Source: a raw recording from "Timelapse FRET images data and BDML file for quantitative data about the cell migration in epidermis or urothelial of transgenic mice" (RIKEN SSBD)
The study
The authors use intravital two-photon imaging to compare cell movement in ear epidermis and bladder urothelium of anaesthetised adult mice expressing an ERK FRET sensor. Tissue is unwounded, needle-wounded (skin) or laser-ablated (bladder); some wounded mice receive the MEK inhibitor PD0325901 during imaging.

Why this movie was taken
It is one of several needle-wounded ear epidermis recordings with the inhibitor; others have no drug. Cells express cytoplasmic EKAREV-NES, so nuclei look dark. Grey is the CFP channel alone, not a ratio: brightness does not report ERK activity. The skin was wounded with a 29-gauge needle about 2 h before imaging (paper protocol). PD0325901 (5 mg/kg) was injected intravenously during imaging; the frame is unknown (protocol implies about 3 h after wounding, unconfirmed here). 49 frames, 10 min apart, 0 to 480 min; 0.776 µm/pixel, field about 397 µm wide. Each frame is one optical plane, apparently chosen from a z-stack; focus varies, so the layer in view and brightness can change for optical reasons. Frames are not aligned: whole-field jumps can be animal or stage motion. Smoothed, fixed contrast, gamma 0.7. Nobody selected this recording for what it shows.

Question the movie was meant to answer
How do epidermal cells move around a needle wound in a mouse given a MEK inhibitor during imaging?

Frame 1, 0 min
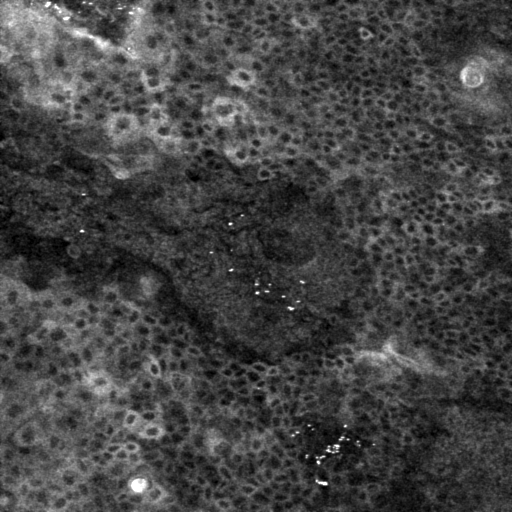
Mouse ear epidermis is a thin, layered sheet. Basal keratinocytes sit on the basement membrane, divide, and send daughters upward, where they enlarge, flatten and are shed as barrier. The cytoplasmic sensor outlines each keratinocyte around an unlabelled nucleus. Small, tightly packed cells on the right are probably basal or near-basal, while the broader cells with widely spaced nuclei at upper and lower left are probably suprabasal, because one optical plane cuts an uneven sheet at different depths. The bright ring at upper right is probably a hair follicle in cross-section.

About 2 h after needling, the wound is open at this level: a tract enters from the left and widens into a central area with no recognisable keratinocytes. Its faint, textured signal could be clot, debris or exposed matrix. Intact cells border it closely, and some along the lower margin look slightly stretched along the edge, though one frame cannot show movement.

In other epithelial wounds, ERK activity spreads outward from the edge as cells move collectively inward, keeping their contacts. PD0325901 blocks MEK, the kinase that activates ERK, so the experiment tests how much this migration depends on ERK signalling. By the protocol, the drug has probably not been given yet, so this is likely the untreated starting state.

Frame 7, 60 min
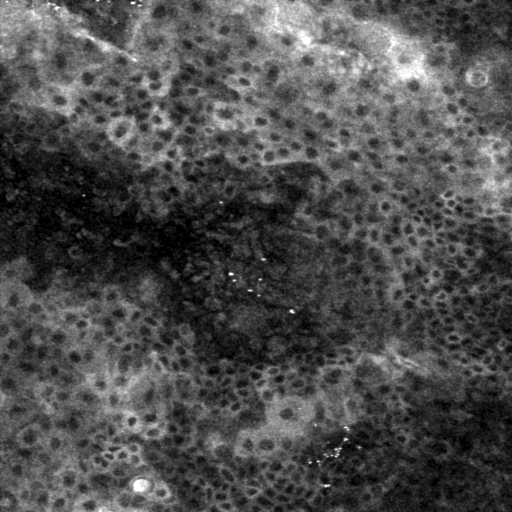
The keratinocytes have begun to move toward the wound, although the gap has not visibly closed. Individual nuclei followed beside its right and lower margins shift inward at roughly 3–4 µm/h between 30 and 60 min. Cells behind the right margin move more slowly, and distant tissue and the follicle stay put, as expected if edge cells crawl and the sheet follows, and not if the whole field drifts.

The most conspicuous change is in which epidermal layer is being sampled. From 30 min, broad cells with widely spaced nuclei replace the small, crowded cells above the wound, spreading toward the follicle within about 20 min, and a smaller patch appears below the wound by 50 min. Basal cells cannot enlarge and differentiate that fast, so suprabasal cells have probably entered the plane through focus drift, tissue swelling or tilting. Their sheet ends in a smooth border over the wound's upper rim, which barely advances after 40 min.

Small rounded bodies in the tract may be dying keratinocytes or leukocytes. By the protocol, the inhibitor may be given about now, so no drug effect can be inferred.

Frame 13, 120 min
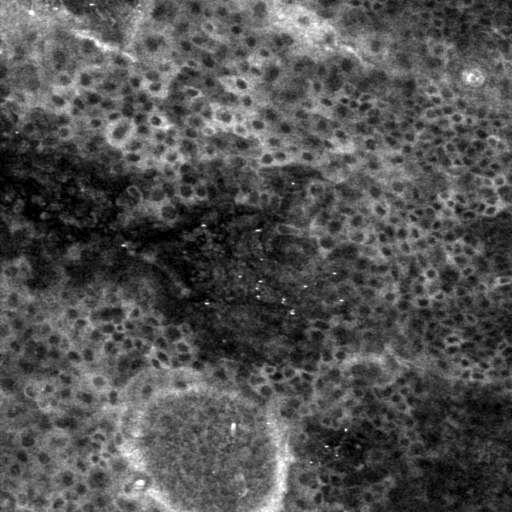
The keratinocytes are advancing into the wound, most clearly from its right margin, though the gap remains open. Nuclei followed individually there move inward at about 5 µm/h between 60 and 90 min and about 2.5 µm/h between 90 and 120 min; cells farther back move more slowly and distant tissue is still. This graded, convergent motion fits a sheet migrating behind its edge, and a change of focus alone would not readily produce it. The lower margin also moves in at about 3 µm/h, but the ring growing behind it may be pushing those cells. At the upper left, a row of rounded cells becomes clear inside the rim while the suprabasal border stays nearly fixed; basal cells may be advancing beneath that lip, but a deeper focus would also reveal them.

The most dramatic change, a ring below the wound, is probably not migration. It emerges among suprabasal cells at 70 min, expands quickly by 80 min, then slows, reaching about 130 µm across. From outside inward, small cells give way to broad cells, a bright rim and a nucleus-free interior, as expected where the skin surface dips through the plane, perhaps under a bubble or fluid; a superficial blister is possible. The drug may now be present, but its timing is unconfirmed, and the right margin has slowed without stopping.

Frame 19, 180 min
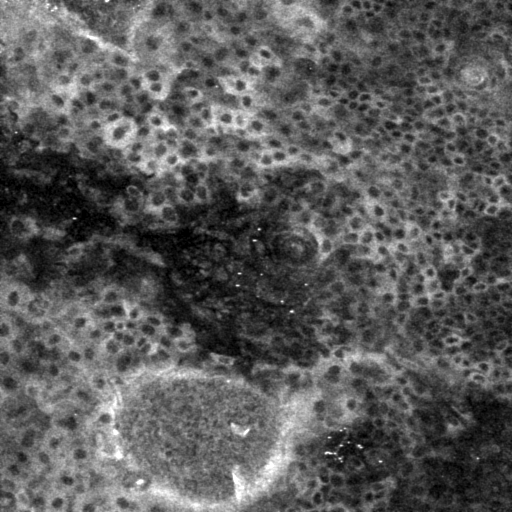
The keratinocytes around the wound keep moving inward until about 150 min, then slow sharply together. Nuclei near the right and lower margins still advance at about 2.5 µm/h between 120 and 150 min, but at under 1 µm/h between 150 and 180 min, and those along the upper side fall from about 1.3 to 0.6 µm/h. The same nuclei remain visible throughout, so this is a change in movement rather than in the layer sampled. Loss of ERK-driven migration would fit, since PD0325901 is probably on board by now. But the injection time is unknown, and tissue tension or an obstacle in the wound could also brake the sheet.

In the left tract, soft-edged strands and one nucleated cell have become clearer. They could be keratinocytes or leukocytes entering, or tissue from another depth.

The ring below widened mainly by 140–150 min, then held. Hazy superficial layers replaced the small cells between it and the wound too abruptly for differentiation, supporting a surface depression. Concentric layers at the wound's right margin sharpen in place, probably a hair follicle or cornified debris coming into focus.

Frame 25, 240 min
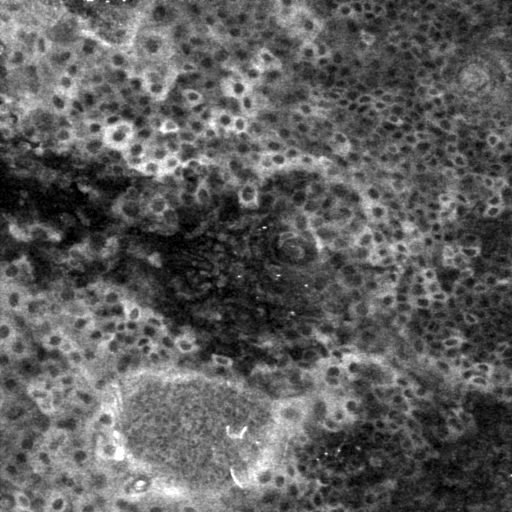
The keratinocytes around the wound remain largely stalled, and the gap stays open. Along the lower-left edge, the same small cluster, its leading rounded cell and the box-shaped cell beside the gap hold position to within about a cell width for the hour. The upper rim and several recognisable cells behind the right margin are similarly fixed. This persistence would fit MEK inhibition removing ERK-driven migration, but without the injection time or an untreated comparison it remains only consistent with that.

One possible exception is the pocket between the upper rim and the concentric structure, where small nucleated cells become clear from about 210 min. They sharpen largely in place while cells farther left blur, so a change in depth is likelier than rapid entry. In the left tract, the soft strands break into irregular clumps, perhaps degenerating tissue, leukocytes or a different plane.

The ring's nucleus-free interior retreats on its right side as nucleated cells appear within the rim, while its left side holds. The surface depression is probably becoming shallower or tilting there.

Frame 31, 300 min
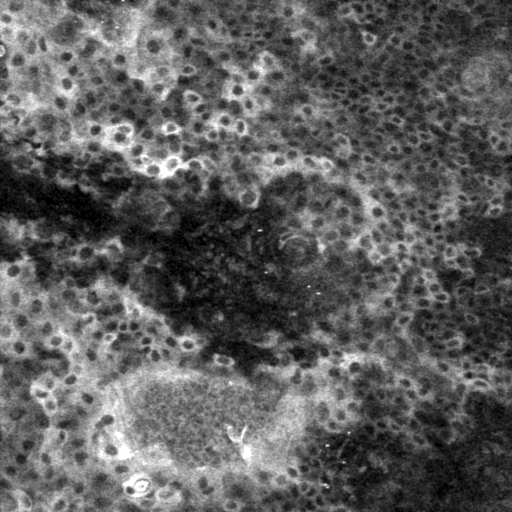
The keratinocytes bordering the wound still barely advance, and the gap remains open. Nuclei around the margins creep inward at about 1 µm/h or less, and the rounded cell leading the lower-left cluster, the box-shaped cell beside it and the rounded cell under the upper rim all hold position to within about a cell width. A margin this quiet for more than two hours is consistent with blocked ERK-driven migration, but a mechanically hindered or naturally slow wound could look the same.

In the left tract, the irregular clumps along the lower side resolve by 290–300 min into a few clearly nucleated cells, probably keratinocytes. One nucleus, faint at 260 min, shifts only a few micrometres toward the gap by 300 min. Slow creeping is possible, but because the rounded cells under the opposite rim blur as these sharpen, a change in depth or tilt explains most of their appearance.

The ring's nucleus-free interior shrinks further, now mainly from below, where nucleated cells surface, and on the left by 290–300 min. The surface depression is probably relaxing more broadly, rather than being filled by migrating cells.

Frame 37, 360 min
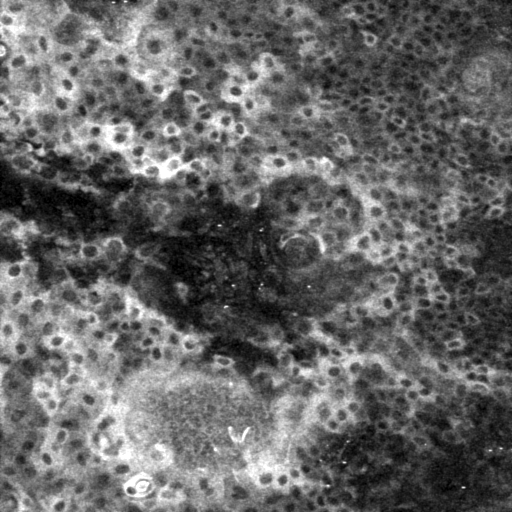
The wound-edge keratinocytes still barely advance, creeping inward at no more than about 1 µm/h, and the gap stays open. The lower-left leading cell, the box-shaped cell and the rounded cell under the upper rim remain within about a cell width of their positions at 300 min. This continued stall fits MEK inhibition but cannot show that the drug caused it.

The nucleated cells along the lower side of the left tract persist and sharpen, supporting their identity as keratinocytes rather than passing debris. They barely shift, so the tract is not visibly closing there, although a faint, elongated cell outline now appears beside them. Cells also become clearer along the lower-right margin, while those behind them hold position. Entry from below is possible, but a gradual change in depth or tilt is likelier.

The surface depression probably keeps relaxing: its left rim softens and sharply outlined, nucleated cells emerge at its lower right. Their appearance in place suggests tissue rising into the plane rather than cells crawling inward.

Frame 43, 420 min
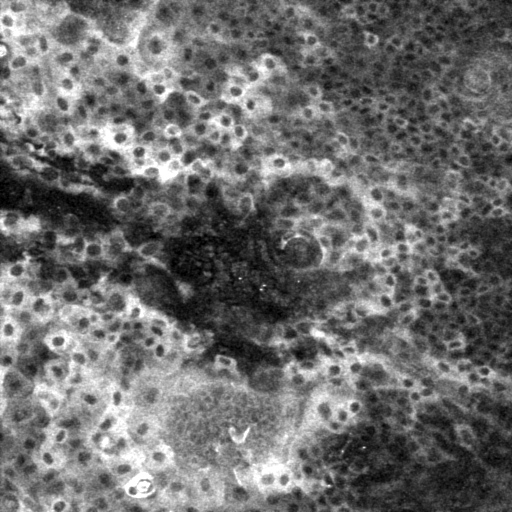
The wound-edge keratinocytes still make no clear net advance, and the gap remains open. The lower-left leading cell loses sharpness but, like the box-shaped cell, stays within about a cell width of its position at 360 min. The persistent stall still fits MEK inhibition without establishing it as the cause.

In the left tract, the elongated cell beside the nucleated keratinocytes gains a clearer body and a thin extension toward the gap. It may be a spreading keratinocyte or another wound cell, but its body barely moves, so this is not evidence of crawling. Rounded cells under the opposite rim also sharpen in place, and dark clefts split the tract's upper lip more distinctly; a depth change is likelier than cells arriving or tissue newly tearing.

The surface depression probably keeps relaxing, now mainly on its left, where broad, nucleated suprabasal cells emerge within the former haze by 420 min. Their widely spaced nuclei suggest a slightly deeper layer rising into the plane, not migrating cells filling a hole.

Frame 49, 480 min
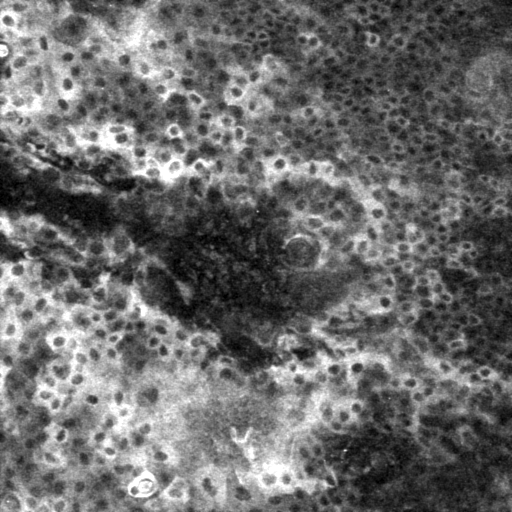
The wound is still open at the end of recording, about 10 h after needling, and its edge keratinocytes show no clear net advance. The lower-left leading cell and the concentric structure stay in place. The box-shaped cell persists until 470 min, then fades by 480 min as a nucleus just below it becomes clearer, probably because another level of the tissue has entered the plane rather than because the cell moved.

In the left tract, the nucleated keratinocytes remain recognisable and nearly stationary to the end. The elongated cell beside them loses its distinct body by 480 min, although part of its extension remains, and the rounded cells under the opposite rim blur, so a change of depth is again likely and spreading into the gap is not established. Patchy tissue along the lower margin makes the dark cleft look narrower, but without traceable crawling cells this is not evidence of closure.

The surface depression remains nucleus-free centrally, though its left boundary fades further, suggesting incomplete relaxation. Overall, the prolonged stall after an earlier inward advance is compatible with MEK inhibition, but this movie alone cannot separate drug action from mechanical effects.

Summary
Epidermis is a layered sheet of keratinocytes, renewed by dividing basal cells. At wounds in mouse skin, ERK activity spreads back from the edge and helps draw follower cells forward (PMC7383902). Here, about 2 h after needling, the wound is open and bordered by small, probably basal or near-basal, cells and broader suprabasal cells (0 min). Edge cells then converge on it: nuclei at the right margin move inward at about 4–5 µm/h between 30 and 90 min and about 2.5 µm/h until 150 min, while distant tissue stays still. At about 150 min they slow sharply, and from then to 480 min the margins mostly creep at about 1 µm/h or less. Cells that appear in the pocket beside the concentric structure (from 210 min) and in the left tract (from 290 min) sharpen largely in place. Below the wound, a nucleus-free disc ringed by superficial layers appears at 70 min, widens to 150 min, then shrinks from about 180–240 min, probably as a surface depression relaxes. The wound remains open at 480 min.

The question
The movie answers this partly. Keratinocytes first move toward the wound, fastest near its edge, then almost stop at about 150 min, roughly 4.5 h after wounding. In one undrugged recording of the same dataset, cells around the wound instead speed up, from about 0.5 to 2.4 µm/h over 4 h, keep near 3 µm/h for hours, and cover the gap by about 12 h of imaging. Measured the same way, this movie peaks near 2.2 µm/h at 60–120 min and falls to about 0.6 µm/h. That is what blocked ERK-driven migration would look like, but it does not prove the cause. The injection frame is unknown, grey shows CFP rather than ERK activity, only one undrugged wound was compared, and of two other inhibitor recordings one slows similarly but later while the other keeps moving variably. Changing depth confounds several later appearances, and the growing disc may push the lower margin. Tracking in full z-stacks, with known injection times and matched wounds, is needed.

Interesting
1. The superficial epidermis probably dips, then partly recovers, below the wound. A curved bright mark inside the disc stays almost still from 240 to 480 min while the disc shrinks around it, favouring relaxation over cells crawling in. Pressure, a bubble or local swelling could cause it. Moderately sure; check the surface in z-stacks and repeat with different mounting.

2. The concentric structure at the wound's right margin stays put from 180 to 480 min, with small nucleated cells beside it. It could be a hair follicle, whose cells help resurface other skin wounds (PMC5339881), or cornified debris. Low confidence; use z-stacks, follicle markers and lineage tracing.

3. A tapered bright body persists inside the gap near its lower-left edge at 360 and 480 min. It could be an isolated keratinocyte, a leukocyte, a fibroblast or debris; its near immobility argues against active patrolling. Low confidence; use keratin-14, CD45 and PDGFRα labelling with faster imaging.

